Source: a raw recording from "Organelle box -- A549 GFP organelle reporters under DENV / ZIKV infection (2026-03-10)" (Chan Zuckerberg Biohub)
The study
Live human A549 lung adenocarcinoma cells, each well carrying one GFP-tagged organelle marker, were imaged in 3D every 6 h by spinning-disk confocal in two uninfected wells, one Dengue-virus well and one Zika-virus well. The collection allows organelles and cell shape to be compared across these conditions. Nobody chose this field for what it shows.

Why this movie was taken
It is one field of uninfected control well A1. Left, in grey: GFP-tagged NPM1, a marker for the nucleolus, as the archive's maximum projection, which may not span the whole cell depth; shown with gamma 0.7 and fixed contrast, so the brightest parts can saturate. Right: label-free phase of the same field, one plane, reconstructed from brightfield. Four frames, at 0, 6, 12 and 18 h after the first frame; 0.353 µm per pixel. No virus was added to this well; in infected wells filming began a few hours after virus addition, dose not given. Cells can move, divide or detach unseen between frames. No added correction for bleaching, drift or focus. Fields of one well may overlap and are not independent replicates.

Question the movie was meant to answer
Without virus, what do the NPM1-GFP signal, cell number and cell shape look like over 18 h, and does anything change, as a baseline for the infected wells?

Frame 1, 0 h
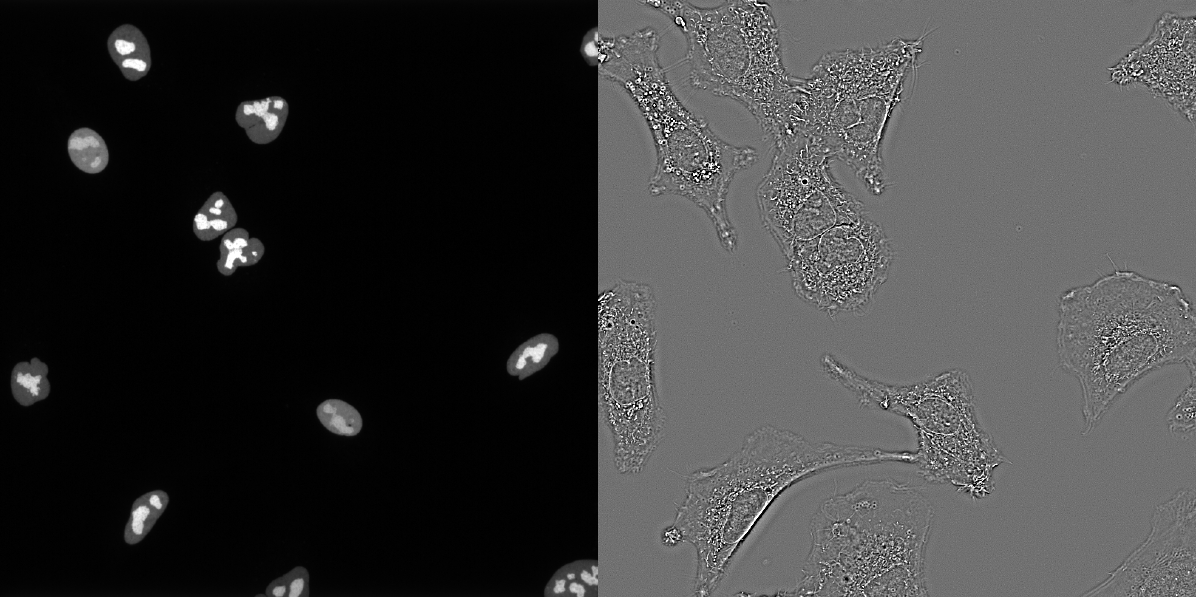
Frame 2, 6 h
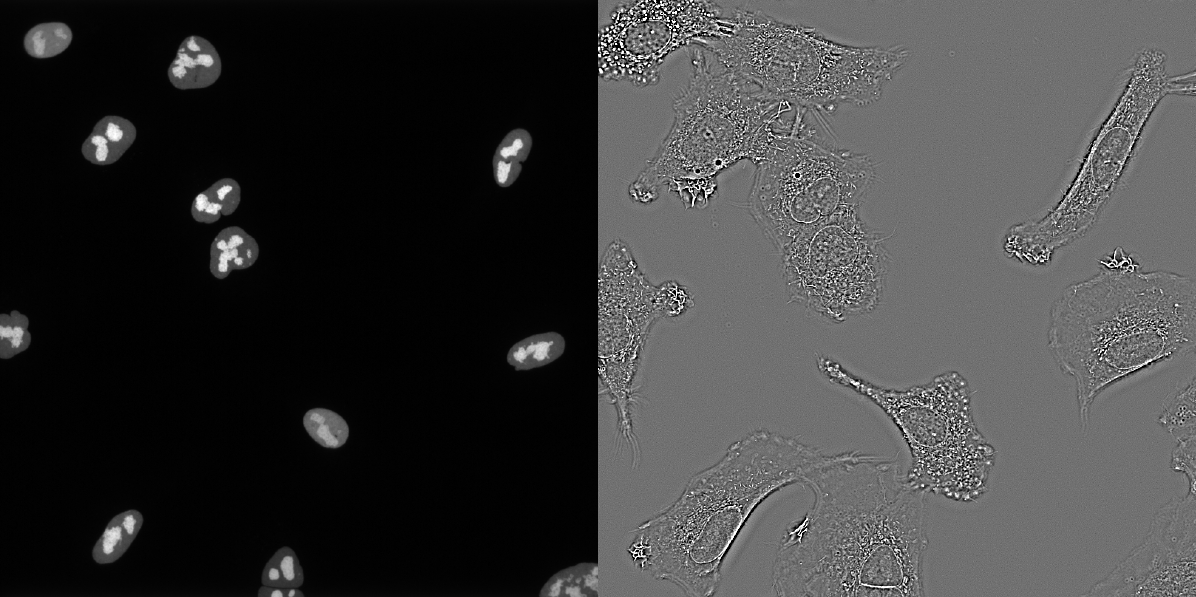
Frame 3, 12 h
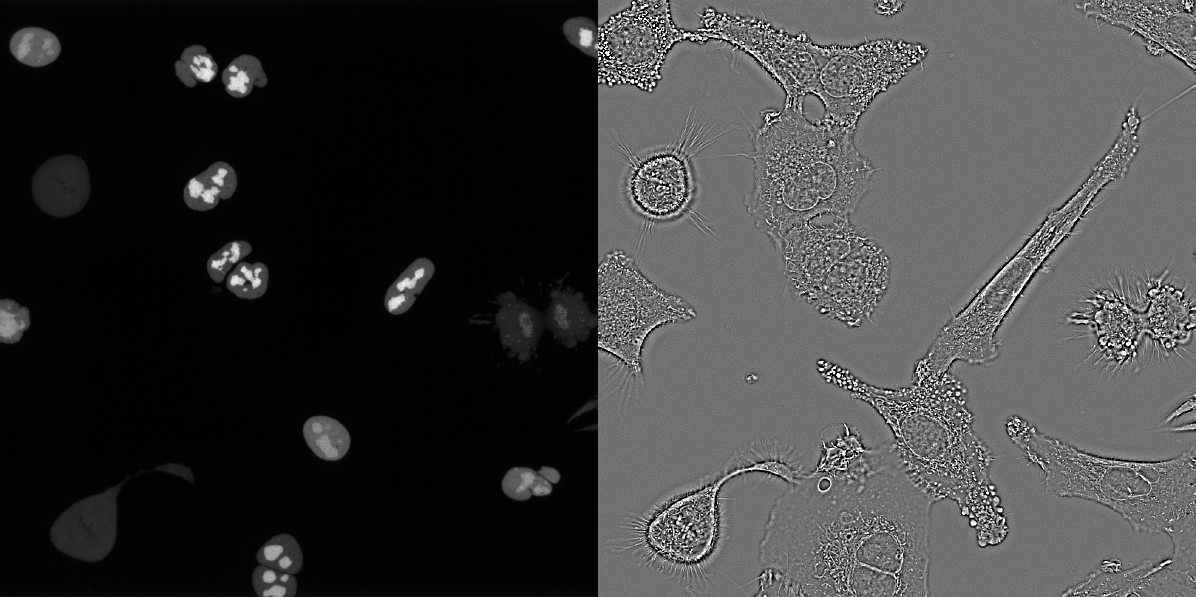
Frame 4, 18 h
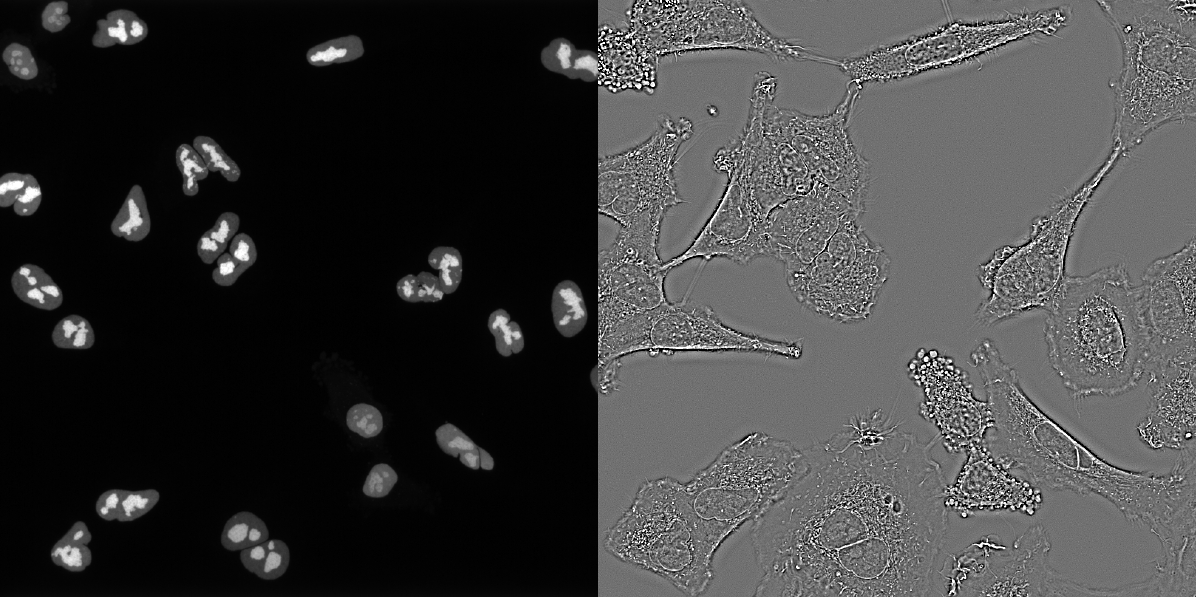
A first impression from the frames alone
Low nucleolar share of NPM1 appears to be inherited through division. Each original dispersed nucleus keeps a low ratio through 12 h and is replaced at 18 h by two smaller nuclei with the same pattern, while the likely daughters of other mitotic cells have bright, consolidated nucleoli. Mitosis dissolves nucleoli, so a pattern that returns in both daughters suggests a cause carried by the cell, for example an altered tagged allele, a different ratio of tagged to untagged NPM1, or a stable rRNA-synthesis state. A mixed reporter population would confound infected-well scoring. Parentage is inferred across 6 h gaps, and incomplete reassembly could imitate inheritance.

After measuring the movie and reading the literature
Two lasting NPM1 nucleolar patterns in A549 cells
In this GFP-tagged culture some cells keep NPM1 tightly in their nucleoli and others spread it more through the nucleus, and in all 13 cleanly linked divisions both daughters had the mother's pattern, most simply because the culture mixes two cell lineages, though the cause was not tested.

What cannot be tested here comes first: there is no continuous film of a division and no genetics, so parentage is inferred across 6 h gaps and the cause is open.

NPM1 normally concentrates in nucleoli, which dissolve in mitosis and rebuild in each daughter. The first reader noticed two nuclei in which NPM1-GFP was unusually spread out, with apparent daughters alike. The pixels bear this out. With the display gamma undone, the nucleolus-to-nucleoplasm ratio of the two nuclei is 1.5-1.8 for 12 h and their four apparent daughters read 1.4-1.7, while neighbours are mostly 3-5.

It is not a quirk of two cells. In four uninfected fields the ratio forms two groups, near 1.7 and 4.1. Dispersed nuclei have dimmer nucleoli and brighter nucleoplasm at similar size. Both kinds lie side by side with equally sharp rims, so focus, bleaching and clipping do not explain it. The maximum projection might shift ratios but hardly creates two classes.

Because my first lineages were drawn by eye, I relinked the nuclei from position and area alone. Of 14 divisions found, one was a split nucleus. In the other 13, all 26 daughters had the mother's class; 8 of 13 would be expected by chance even with each sister pair counted once (p=0.0006). Only three of these mothers were dispersed, so the dispersed side is thin; by eye there are seven. By eye too, two B1 dispersed pairs stayed dispersed 12 h after division, against slow reassembly, and bright daughters in early G1 already read 3.2-4.7.

Some evidence cuts the other way. The blind tracker shows 10 class changes in 151 links. Those I checked are swapped neighbours or mottled, prophase-like nuclei, which briefly read low; I did not inspect all ten. One link of the main example is ambiguous by position and rests on cell texture in phase. Low cells looked more granular, but that holds statistically in B1_5 and hardly elsewhere.

The plainest reading is a culture mixing two lineages. They may differ in the tagged allele: edited populations carry mixed alleles (PMC11037917, the nearest paper I opened). The record does not say how the line was made. A heritable nucleolar state is possible but less likely (about 15%).

The practical point stands for the fields counted: about a quarter of uninfected nucleus-frames, 0-40% by field, look NPM1-dispersed without virus. Scoring NPM1 release in infected wells would need to separate these classes.

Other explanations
1. Incomplete nucleolar reassembly after mitosis (about 3% as the whole explanation). For: nuclei at cytokinesis read low in the bright lineage too (1.5, B1_5 frame 3). Against: main-movie mothers are low for 12 h before dividing; by eye, low B1 daughters stay low 12 h later; bright daughters with early-G1 cytoplasmic GFP already read 3.2-4.7 against 1.5-2.1 for low ones.

2. Cell-cycle phase (about 5%). For: prophase-like nuclei read low transiently. Against: these are mottled, while stable low nuclei keep compact nucleoli; class areas are equal and both classes include newborn and large nuclei.

3. Nucleolar stress (about 8%). For: stress moves NPM1 out of nucleoli (PMC5133708); some low cells are granular. Against: low cells divide, and the pattern is two-class and lasts across division.

4. Focus, bleaching, saturation, display, projection (about 2%). Against: neighbours in one frame, equal rim sharpness (0.278 v 0.277), opposite sign in the two compartments. Clipping would only shrink the gap. Flattening a thick nucleus adds nucleoplasm over nucleoli and could lower R; nuclear height was not measured.

5. Shared surroundings rather than descent (about 10%). Sisters stay neighbours and usually share a field. Against: bright and low cells touch (B1_5 frame 3, 1.7 beside 4.6).

6. Wrong parentage. The blind linker favours nearby nuclei, so it may pair related cells that are not mother and daughters; that would still be shared lineage or place, but not proof of division.

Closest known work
Nearest opened: PMC11037917 (passages), split-mNeonGreen tagging in iPSCs. Isolated clones carried different mixes of tagged, mutated-tag, indel and wild-type alleles and differed in brightness. Same: edited populations are genetic mixtures. Differs: no NPM1 in the passages read, other cell, no lineage test of localisation.

PMC12075812 (passages opened): many imprecise integrations in CRISPR tagging of RPE1, most positive cells localising as expected. Same candidate mechanism; other genes, no lineages.

PMC5133708 (passages opened): EGFP-NPM1 disperses to the nucleoplasm under oxidative stress. Same direction; acute and induced.

PMC8468273 (search abstract only): C-terminal NPM1 mutants in leukaemia go to the cytoplasm; here the signal stays nuclear.

PMC4786410, PMC5827731 (search abstracts only): physical basis of NPM1 entry into nucleoli, not its inheritance.

Left as new: the two-class, division-stable NPM1-GFP pattern in this A549 line. Nothing retrieved described it.

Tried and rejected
Single-threshold segmentation merged touching nuclei and took in mitotic cytoplasm; replaced by watershed, which over-split a few nuclei, including one in the blind division list, now dropped. A first blind-linking script failed for a missing library and was rewritten. DENV frame 2 is dim with more low nuclei (8/12), so no viral effect is claimed. Higher GFP level as cause is rejected: the low class has if anything less. A general link between low R and granular cytoplasm is withdrawn: pooled p values counted cells repeatedly and mixed fields, and field-by-field tests are mostly not significant.

